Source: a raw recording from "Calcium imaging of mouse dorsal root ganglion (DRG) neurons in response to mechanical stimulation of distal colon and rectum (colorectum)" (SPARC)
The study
The authors record from ganglia (T12 to S1) kept ex vivo and still connected to the distal colon and rectum, to characterise how colorectal sensory neurons respond to mechanical and chemical stimuli and where these neurons lie.

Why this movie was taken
It is one of many recordings in the collection, not chosen for what it shows, so it may be uneventful. It films the S1 ganglion of mouse 20200618 (male, 25.8 weeks, saline group). VGLUT2 sensory neurons express GCaMP6f (brighter when calcium rises); only a small share of a ganglion's neurons serve the colon. The stimulus, read from the file name, is fluid flow along the colorectal lining (mucosal shear; 20-30 ml/min in the record); onset times are not recorded. Top: widefield fluorescence, reduced in size. Bottom: same field, aligned, showing each spot's rise over its baseline relative to its surroundings (black none, white 4%), lightly smoothed. It hides field-wide changes; focus shifts, movement, debris or dust can light it up. 175 frames, 0 to 34.8 s; one in 12 kept, so brief events can be missed. Scale not recorded.

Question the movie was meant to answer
Do any neurons in this ganglion change calcium during the recording with mucosal shear, and if so which, when and for how long?

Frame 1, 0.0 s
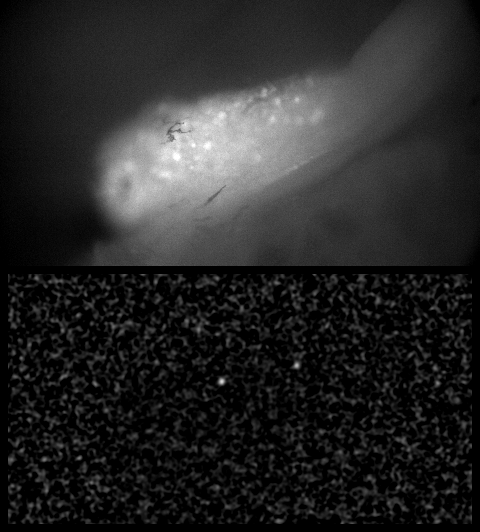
The S1 dorsal root ganglion holds the cell bodies of sensory neurons, each sending one branch to the periphery and another to the spinal cord. The pale band leaving one end is probably a nerve or root carrying these axons. In colorectal afferents, deformation of the endings in the gut wall opens mechanically gated channels. If the resulting spikes invade the soma, voltage-gated calcium channels open and GCaMP6f brightens; calcium is then pumped out or stored, and the signal usually fades over a second or so. The experiment asks whether flow along the mucosa recruits any of these neurons. Few S1 cells serve the colon, so a sparse response would be expected.

The ganglion is mostly quiet now. Many somata are visible by their resting fluorescence, which reflects GCaMP level and depth as well as calcium, so the brightest are not necessarily active. Two separate neurons already stand above their own baselines: one in the middle of the ganglion, the other nearer the nerve-like band. Both match bright round somata in the raw view, which favours raised calcium over debris. With flow onset unknown, they may be firing spontaneously or responding to shear already under way; a small focus shift also remains possible until their time course is seen.

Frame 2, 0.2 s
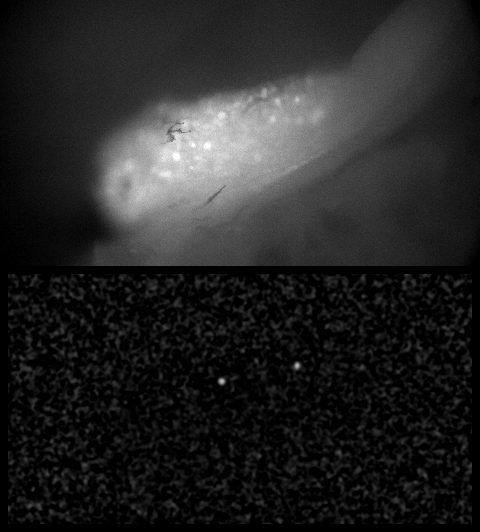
The same two neurons still hold raised calcium, and no other soma has joined them. Each signal stays on its own cell body at about the same strength while the surrounding speckle changes, so neither is a one-frame noise fluctuation. Equally bright neighbouring somata show no rise, which makes a general focus shift less likely, though not excluded.

A fifth of a second is too short to separate the possible causes. GCaMP6f releases calcium over several tenths of a second, so a steady signal could be ongoing firing that keeps the soma's calcium channels opening, or the slow tail of a burst that ended before the recording. A fall over the next second or so would favour the tail, and a plateau would favour sustained firing or a lastingly high resting level. Neither rise was filmed, so neither can yet be tied to mucosal shear.

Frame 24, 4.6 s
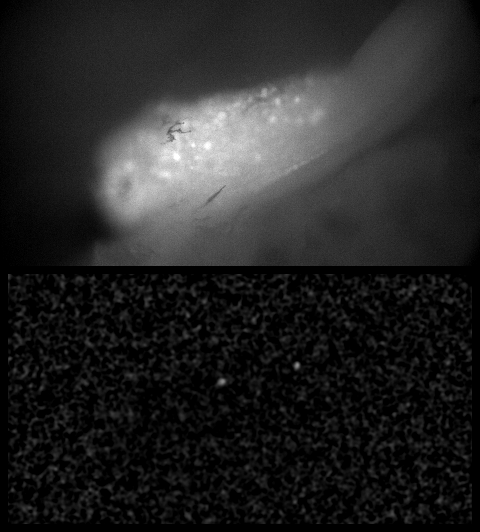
A third neuron has fired in two bouts while the first two slowly lose calcium. Near the ganglion's margin a compact signal rose within about half a second to nearly 3% at 0.8 s, dipped, climbed to about 4% at 2.4 to 3.0 s and was gone by 3.8 s. It is as wide as the two active somata and coincides with a faint round body inside the margin, about one and a half cell widths from the thin bright edge. That edge does not shift when the signal appears, so movement is unlikely. A quick rise with a fall in about a second is what a short spike train does to GCaMP6f: calcium floods in through voltage-gated channels, then pumps remove it.

The two first neurons still hold most of their raised calcium after more than four seconds, falling by only about 0.2% each second. That is too slow for the leftover of a brief burst. Firing that is tapering off, or a slowly falling resting level, fits better. Mitochondrial release is possible, but in sensory neurons mitochondria matter mainly after large loads (PMC6709205). The margin neuron's rise was filmed, yet without a known flow onset it could be spontaneous as well as shear-driven.

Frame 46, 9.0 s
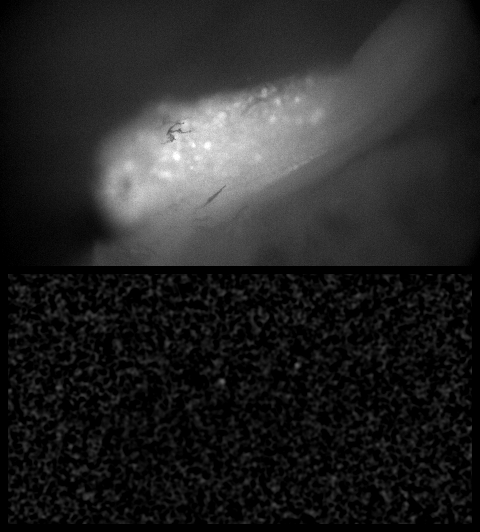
Both of the first neurons are losing calcium, with clearance ahead of entry, but each still stands clearly above its baseline. The cell nearer the nerve-like band fell faster, to about half of its starting rise by 7 s, and has since held nearly level. The middle cell has lost a similar share more evenly, at a little under 0.2% each second. The pause in the first cell suggests that calcium entry, perhaps from sparse firing, is again balancing removal. A fall spread over many seconds outlasts GCaMP6f's own decay, so it reflects the cells' calcium or a slow change in resting signal.

The other bright somata in the same plane stay level, and the tissue keeps its position and sharpness. Bleaching or focus drift shared by the field therefore cannot explain the two declines. The margin neuron has been quiet apart from a weak, brief rise at about 7.6 s, barely above the noise. No new neuron has been recruited, so nothing here identifies a shear response.

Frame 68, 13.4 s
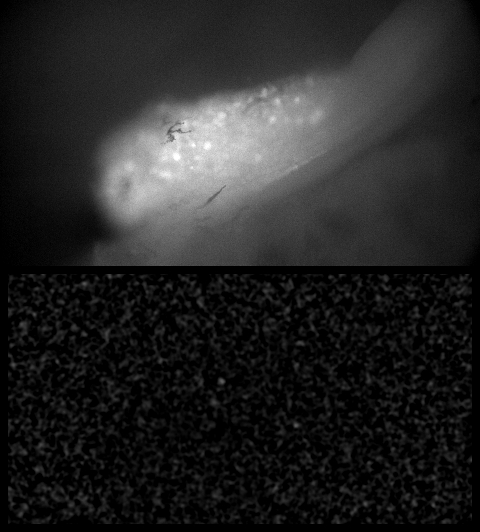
The margin neuron has resumed firing in small bouts. Its calcium rose to about 2% near 12 s, fell within a second, and is rising again now on the same cell body that burst earlier. The neighbouring bright edge has neither moved nor sharpened, so repeated short spike trains are the likelier source.

The two neurons raised from the start have not returned to baseline. The cell nearer the nerve-like band held its level until about 12 s and now keeps about a third of its starting rise; its flicker near 11.2 s is no larger than the noise. The middle cell keeps about half and is still falling slowly. Their different paths weaken the idea of one shared input that ended.

A faint, broad signal has also begun to build beside the middle neuron since about 11 s, reaching only about 1%. At this size it could be a neuron below the focal plane starting to take up calcium. No sudden rise across several neurons marks a shear onset.

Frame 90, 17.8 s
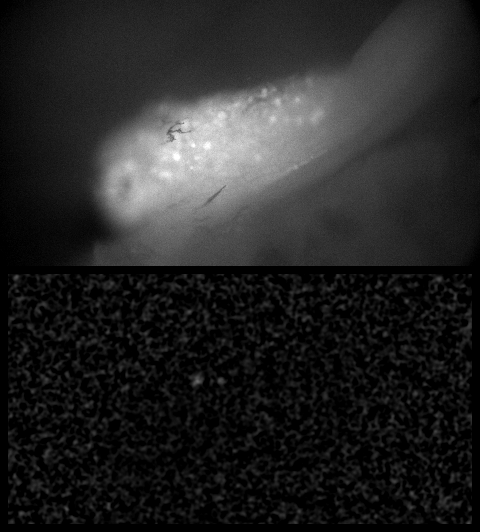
Calcium is rising slowly in a broad patch in the middle of the ganglion, beside the neuron that was already raised. It has built up steadily over several seconds to nearly 2% and now outshines its neighbour. If it is a neuron, calcium entry has outpaced clearance, as when sparse firing quickens. The signal is about twice as wide as the other active somata, which suits a deeper cell blurred by scattering tissue, or two cells overlapping. It lies near the dark branched material, but that material has not moved against the tissue, so a movement artefact is unlikely.

The margin neuron fired again, with calcium peaking near 14.0 s and 15.3 s and back at rest by about 16.2 s. The cell nearer the nerve-like band has only now come down to about its baseline, while the middle cell keeps a small, shrinking elevation. Both the patch and the margin bursts have filmed rises, but they differ in timing and shape, and without a known flow onset neither can be called a shear response.

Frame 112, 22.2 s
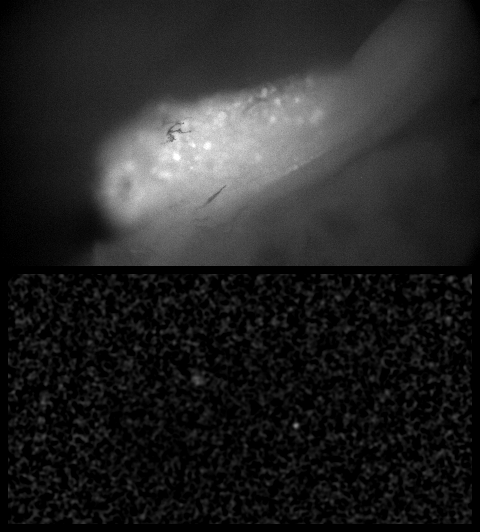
The margin neuron has fired its strongest train since the opening seconds. Calcium began to rise at 20.8 s, peaked near 3.6% at 21.8 s and is falling again now. The signal sits on the same small cell body as its earlier bursts, and neither the nearby edge nor the tissue moved with it. A rise over about a second suggests several spikes in succession, since one spike would lift GCaMP6f in a single step.

The middle neuron raised since the start is now hard to see, with less than a fifth of its first elevation left. It is still falling at about 0.2% each second with no sign of levelling, so it has not reached a resting value. A nearly straight decline of this kind looks less like a calcium load being cleared, which should slow as it empties, than like tapering firing or a drifting resting level.

The patch beside it dipped slightly near 20 s, then went on building to about 2%. With the tissue steady, this is more likely a small change in firing, or noise, than a focus shift. The cell nearer the nerve-like band stays at baseline. The activity remains unsynchronised, and shear still has no identifiable response.

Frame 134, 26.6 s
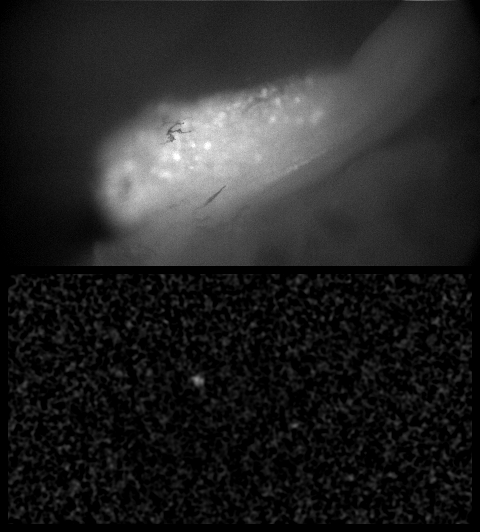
Another neuron in the middle of the ganglion has fired a short burst. Beyond the patch, a compact signal rose from 25.2 s to nearly 4% at 25.8 s and was gone by 26.6 s. It lasted about a second and is as wide as the other active somata, so it is neither a flicker of one frame nor passing debris. A weaker rise at the same place near 23.3 s may have been one or two earlier spikes. No distinct resting soma shows there, so the cell is probably dim or lies within bright neighbours.

The broad patch has kept its calcium raised and strengthened to about 2.5%. Calcium entry must nearly balance clearance, as with sustained low-rate firing. The signal has built and held for about 15 s, much longer than GCaMP6f's decay after a single burst. The tissue around it is steady, which makes movement of the dark material an unlikely cause.

The margin neuron shows only weak rises near 23.4 s and 26.5 s. The middle neuron keeps drifting down, and the cell nearer the nerve-like band stays at baseline. The burst and the patch began many seconds apart, giving no common onset to link with shear.

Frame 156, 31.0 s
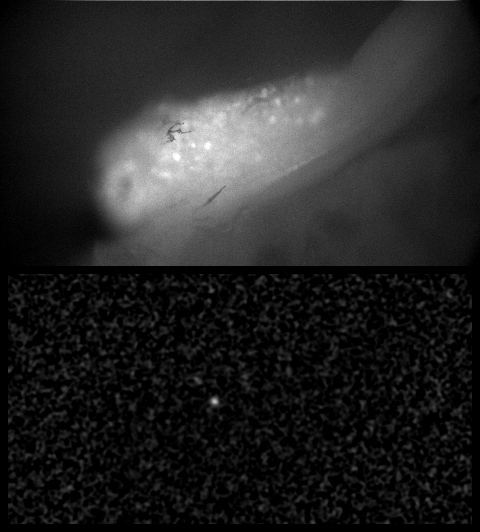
The neuron that burst at 25.8 s is firing again, and more strongly. Its calcium took off at about 30.4 s and has climbed to 3 to 4% at exactly the same place. A weak rise near 29.4 s came first. The signal has grown over more than half a second, as when successive spikes add calcium faster than pumps remove it. Its repeat at one soma-sized spot makes a neuron far likelier than debris, although no distinct resting soma can be seen there.

The broad patch held about 2.5% until just before 30 s and has since begun to fall, to a little over half of its displayed peak. If it is a neuron, clearance has overtaken entry after nearly 20 s of raised calcium. The fall starts close to the other cell's rise, but the tissue stays in place and in focus as this happens. A common shift is therefore unlikely, and chance timing is enough to explain it.

The whole field had moved by a tiny fraction of a cell width near 27 s. No cell changed sharply with that nudge, so it neither explains the signals nor identifies a shear onset.

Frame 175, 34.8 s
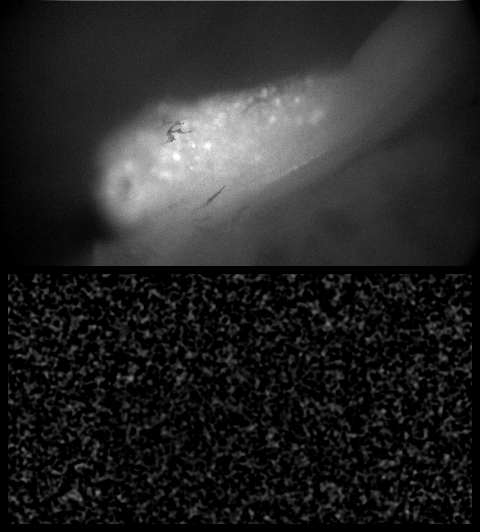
The repeatedly active mid-ganglion neuron is clearing calcium after a longer spike train. Its signal stayed near 4% until about 32 s, fell below half, rose again to about 3% at 33.4 to 33.6 s and is now still about 1% above rest. The second rise suggests another short volley before pumps had finished. Speckle is stronger in the last frame and hides the remainder, but the decline just before it was gradual. At more than four seconds, this bout outlasts GCaMP6f's response to a single spike and is much longer than the same cell's one-second burst at 25.8 s.

The broad patch sank to about its starting level over some three seconds and did not recover. Its removal was steady, as expected when firing stops and extrusion continues. The middle neuron raised at the start goes on losing signal right to the end, so its resting level was never reached in this recording.

Four neurons and one probable deeper one have changed, each on its own schedule. With shear onset unknown, none can be called a shear response.

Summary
Sensory neurons of the S1 ganglion carry signals from the periphery, including the colorectum, to the spinal cord. When spikes invade a soma, calcium enters through voltage-gated channels and GCaMP6f brightens; pumps and internal stores then clear it. Here nearly all bright somata stayed within about half a percent of rest, while five sites changed by 2 to 6%. Two neurons with bright round somata were raised at 0 s. The one nearer the nerve-like band fell to baseline by about 18 s, with a pause from 7 to 12 s; the mid-ganglion one fell almost in a straight line to the end. A small neuron just inside the margin fired repeated bursts, strongest at 0.8, 2.6 and 21.8 s, with weaker ones around 12, 14 and 15.3 s. A broad patch, probably a deeper neuron, rose from about 11 s, held until 30 s and was nearly gone by 34 s. A compact mid-ganglion site burst at 25.8 s and again, for over four seconds, from 30.4 s. The tissue moved by far less than a cell width and stayed in focus, so movement explains none of these.

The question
The movie answers this partly. Calcium changed in four probable neurons and in one blurred site, at the times above; bursts lasted about one to more than four seconds and the slow changes 18 s or longer. Whether shear caused any of it is not answered: the onset is unknown, the sites did not rise together, and no neuron was shown to serve the colon. A shear recording from another plane of this ganglion looks different: two neurons rose together at about 12 s, to about 20% and 5%, and decayed over roughly four and eight seconds or more. Nothing of that kind occurs here. In a distension recording of the same plane, the margin neuron also burst irregularly, up to about 9%, and the neuron nearer the nerve-like band also drifted. Their activity is therefore not specific to shear and may be spontaneous. In published recordings about a fifth of S1 colorectal afferents answered shear but not distension, and none answered both (PMC6513768).

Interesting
1. The margin neuron fired many short bursts at irregular intervals. This could be ongoing firing or a response to irregular contact in the gut. I have high confidence in the bursts and low confidence in their cause. Recording before flow, during timed flow and after blocking the nerve would test it; lidocaine on the nerve has been used to separate spontaneous firing in ganglion imaging (PMC11017743).

2. The middle neuron fell at a nearly constant 0.2% each second while other bright somata stayed level. Clearing a calcium load should slow as it empties, so tapering firing or a drifting resting level fits better. Confidence in the fall is high, in the cause low. A calcium-insensitive reference dye and a longer baseline would separate calcium from other changes in the cell.

3. The patch changed over many seconds while its neighbour burst within one or a few, and the patch began to fall as the neighbour's last bout rose. They could be slowly and rapidly adapting neurons, or unrelated cells timed by chance; coupling through satellite glia is speculative. Repeated timed flow with optical sectioning and retrograde tracing from the colon would test this, and a gap-junction blocker would test coupling.

